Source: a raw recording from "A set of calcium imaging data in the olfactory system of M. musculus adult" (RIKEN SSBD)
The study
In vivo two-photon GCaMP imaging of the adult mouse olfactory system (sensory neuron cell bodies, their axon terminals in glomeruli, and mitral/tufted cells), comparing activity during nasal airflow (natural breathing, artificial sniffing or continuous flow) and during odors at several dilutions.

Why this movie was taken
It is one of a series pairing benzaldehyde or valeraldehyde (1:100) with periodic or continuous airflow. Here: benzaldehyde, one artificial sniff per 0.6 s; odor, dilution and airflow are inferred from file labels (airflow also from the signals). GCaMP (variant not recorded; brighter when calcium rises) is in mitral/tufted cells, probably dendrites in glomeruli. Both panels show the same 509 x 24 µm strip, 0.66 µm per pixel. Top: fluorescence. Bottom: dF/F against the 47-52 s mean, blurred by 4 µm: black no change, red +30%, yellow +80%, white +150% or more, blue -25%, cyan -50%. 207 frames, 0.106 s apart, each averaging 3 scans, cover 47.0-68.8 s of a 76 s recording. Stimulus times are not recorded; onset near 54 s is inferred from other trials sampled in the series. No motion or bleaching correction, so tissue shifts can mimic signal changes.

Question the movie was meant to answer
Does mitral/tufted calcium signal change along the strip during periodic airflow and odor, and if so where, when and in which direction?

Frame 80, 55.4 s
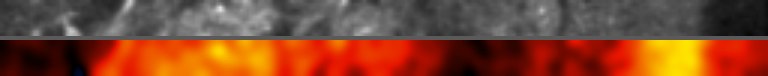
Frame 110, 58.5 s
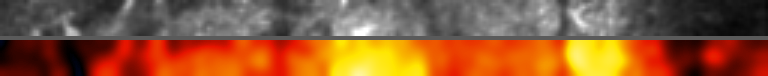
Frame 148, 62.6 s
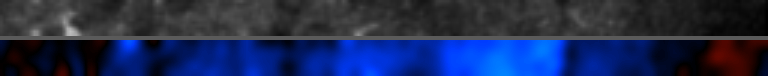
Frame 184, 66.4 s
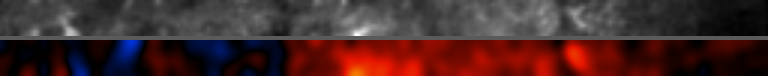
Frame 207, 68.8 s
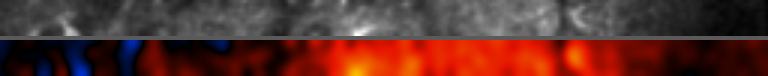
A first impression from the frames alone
Mitral/tufted dendrites nearly stop following sniffs for about a second after odor drive ends. Seen: the peak due near 61.0 s never comes. At 61.3 and 61.9 s most units are below the pre-odor mean, the airflow-driven stretch by about 40-45%, well under its ordinary troughs of about -25%. A clear sniff response returns only near 62.3 s. Inference: if airflow continued, odor left behind a state that cancels the mechanosensory response, such as depressed sensory release, presynaptic or granule-cell inhibition, or after-hyperpolarization. The deepest loss falls in the unit most dependent on airflow, which favours lost airflow drive over generic odor adaptation. A rival is that switching the odor valve briefly interrupted the airflow. The dip in the continuous-flow recording does not exclude this, because that flow could be interrupted too.

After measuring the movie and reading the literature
Strong smell briefly weakens the brain's airflow rhythm
After about six seconds of a strong smell, output-cell endings in one strip of a mouse's smell centre fell below their resting signal in every trial, and in 12 of 18 testable cases (area by trial) the response to the second puff of air afterwards was under a quarter of normal, while other areas still followed that puff.

No flow record or blank-valve trial exists and sensory terminals were not imaged, so the cause is untested; the first sniff after odor also cannot be judged, because it falls on the decay of the last odor response.

Before odor, mitral/tufted signal follows each artificial sniff, every 0.598 s. When about six seconds of odor drive end, the signal falls below its own pre-odor minimum in 30 of 30 unit-trials (five units, six movies). In the airflow-driven stretch of this movie it reaches -0.68, against ordinary troughs of -0.40. A non-responding strip stays flat, and tissue shift is about 1 um.

The second sniff after odor is below a quarter of normal in 12 of 18 testable unit-trials, between a quarter and a half in 4, and above half in 2. At the third sniff 4 of 18 are still below a quarter; at the fourth, 3. A normal sniff added to the continuous-flow decays is recovered at 79-93%, so averaging did not hide it. The reader's 'nearly stop' therefore fits most units for one testable sniff, not all units for a second.

A flow pause cannot explain the second sniff onward. In this movie two units keep 0.45 and 0.61 of that sniff while two others keep 0.17 and 0.18. After valeraldehyde in movie 54, x 175-275 keeps 0.44-0.69 over three sniffs while x 640-700 keeps 0.03-0.16. Under continuous flow, half-recovery takes up to about 4.5 s. At the first sniff, however, every unit lacks a peak, so a pause of one sniff remains possible.

Some loss is proportional to the dimmer signal. After dividing by local brightness, 12 of 18 unit-trials remain below half at the second sniff but only 5 at the third, and the airflow-driven stretch is normal by then. The clearest loss beyond scaling is after valeraldehyde at x 330-700, 8 of 8 unit-trials at the second sniff.

Adaptation in sensory neurons or terminals is my favoured but untested cause; odor and airflow share cAMP, and seconds-long silencing is known in OMP-lacking sensory neurons (PMC7198493), though wild-type cells recovered quickly. Bulb inhibition is a serious rival, since the airflow-driven unit is least excited by valeraldehyde yet falls furthest. In continuous-flow trials deeper dips do go with stronger odor response, which favours overdrive there. Depth in periodic trials tracks pre-odor sniff modulation, so 'deepest unit' says little about mechanism.

The source paper, probably Iwata and colleagues 2017, was not readable and probably plots these trials. None of the passages read in eleven papers reports clean-air sniff loss after odor. Scope: repeated trials of apparently one field, two odors. A new case of a known kind.

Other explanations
1. Airflow pause at valve switching. For: no flow trace; at sniff 1 all 20 unit-trials lack a peak, including the unit that later keeps half; movie 49 has a small dip (-0.05 to -0.12) just before odor arrival, near its noise (SD 0.03-0.05). Against: other units follow sniffs 2-4; odor- and unit-specific recovery; slow return in continuous flow. Whole effect about 5%; contribution to sniff 1 about 30%.

2. Inhibition in the bulb (granule, periglomerular, GABA-B). For: x 440-560 responds least to valeraldehyde yet dips deepest. Against: suppressed mitral/tufted calcium elsewhere nearly always came with reduced glutamate (PMC8059884). About 25%.

3. After-hyperpolarization of mitral/tufted cells. For: in continuous trials deeper dips go with stronger odor response (rho -0.51, -0.78). Against: no such relation in periodic trials (0.22 to 0.38). About 10%.

4. Proportional scaling or indicator nonlinearity near the floor. For: brightness correction normalises most units by sniff 3. Against: a sniff scaled by local brightness should still show 0.33-0.70 at sniff 2 in injection tests; valeraldehyde x 330-700 shows -0.03 to 0.08 (8 of 8 unit-trials). As sole cause about 15%; exaggerates the loss about 60%. Does not explain the drop.

5. Motion, bleaching, display: about 1 um shift against dips tens of um wide; left strip stable. Under 3%.

6. Lingering odor: may explain the enlarged later rhythm and late phase, not the dip.

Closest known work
NEAREST: PMC7198493 (opened). Sensory neurons in slices; odor and mechanical stimuli share cAMP; OMP-lacking neurons are suppressed below basal firing for 4.7 s after a puff, wild-type recover swiftly. Same: seconds-long post-stimulus silencing on a shared odor/mechanical path. Differs: sensory neurons, mutant-dependent, no odor-then-airflow test. Left as new, if not in the source paper: unit- and odor-specific loss of clean-air sniff response in mitral/tufted signal after odor, in vivo.

PMC8059884 (opened): suppressed mitral/tufted calcium usually with reduced glutamate, perhaps sensory adaptation; no clean-air sniff loss in passages read.
PMC8474650 (opened): mitral/tufted adaptation to repeated odor; 6 s intervals.
PMC6597857 (opened): artificial inhalation; small transients after odor from incomplete clearance, opposite sign; clean air measured late.
PMC7378796 (opened): respiration locking; no post-odor loss in passages read.
PMC3027679 (opened): airflow entrains mitral/tufted cells in rat; same limit.
PMC6397952 (opened): responses to concentration decrements. PMC3578271 (opened): juxtaglomerular OFF cells, a possible inhibitory source. PMC5179112, PMC11908152, PMC4219419 (opened): nothing relevant found with the terms used.

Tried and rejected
Airflow pause as sole cause: rejected for sniffs 2-4, not for sniff 1. Proportional scaling as sole cause: rejected for valeraldehyde x 330-700, less clearly for benzaldehyde. Motion: first attempt failed, repeated. Duplicates and saturation: none relevant.

Corrected from my first version: tissue shift is about 1 um, not under 0.5 um (0.66 um applies per display pixel).

Averaging and excerpting: each frame averages 3 scans, giving 5.6 frames per sniff; the pre-odor rhythm is steady and injected sniffs are recovered at 79-93% at sniff 2, so averaging did not create the loss. Offset clipping and normalisation deepen percentages equally before and after. The excerpt ends at 68.8 s, so full recovery is not seen.

Set aside: the ratio at the far right of movie 51 (pre-odor amplitude near zero); two rows of a check with a wrong last odor peak.

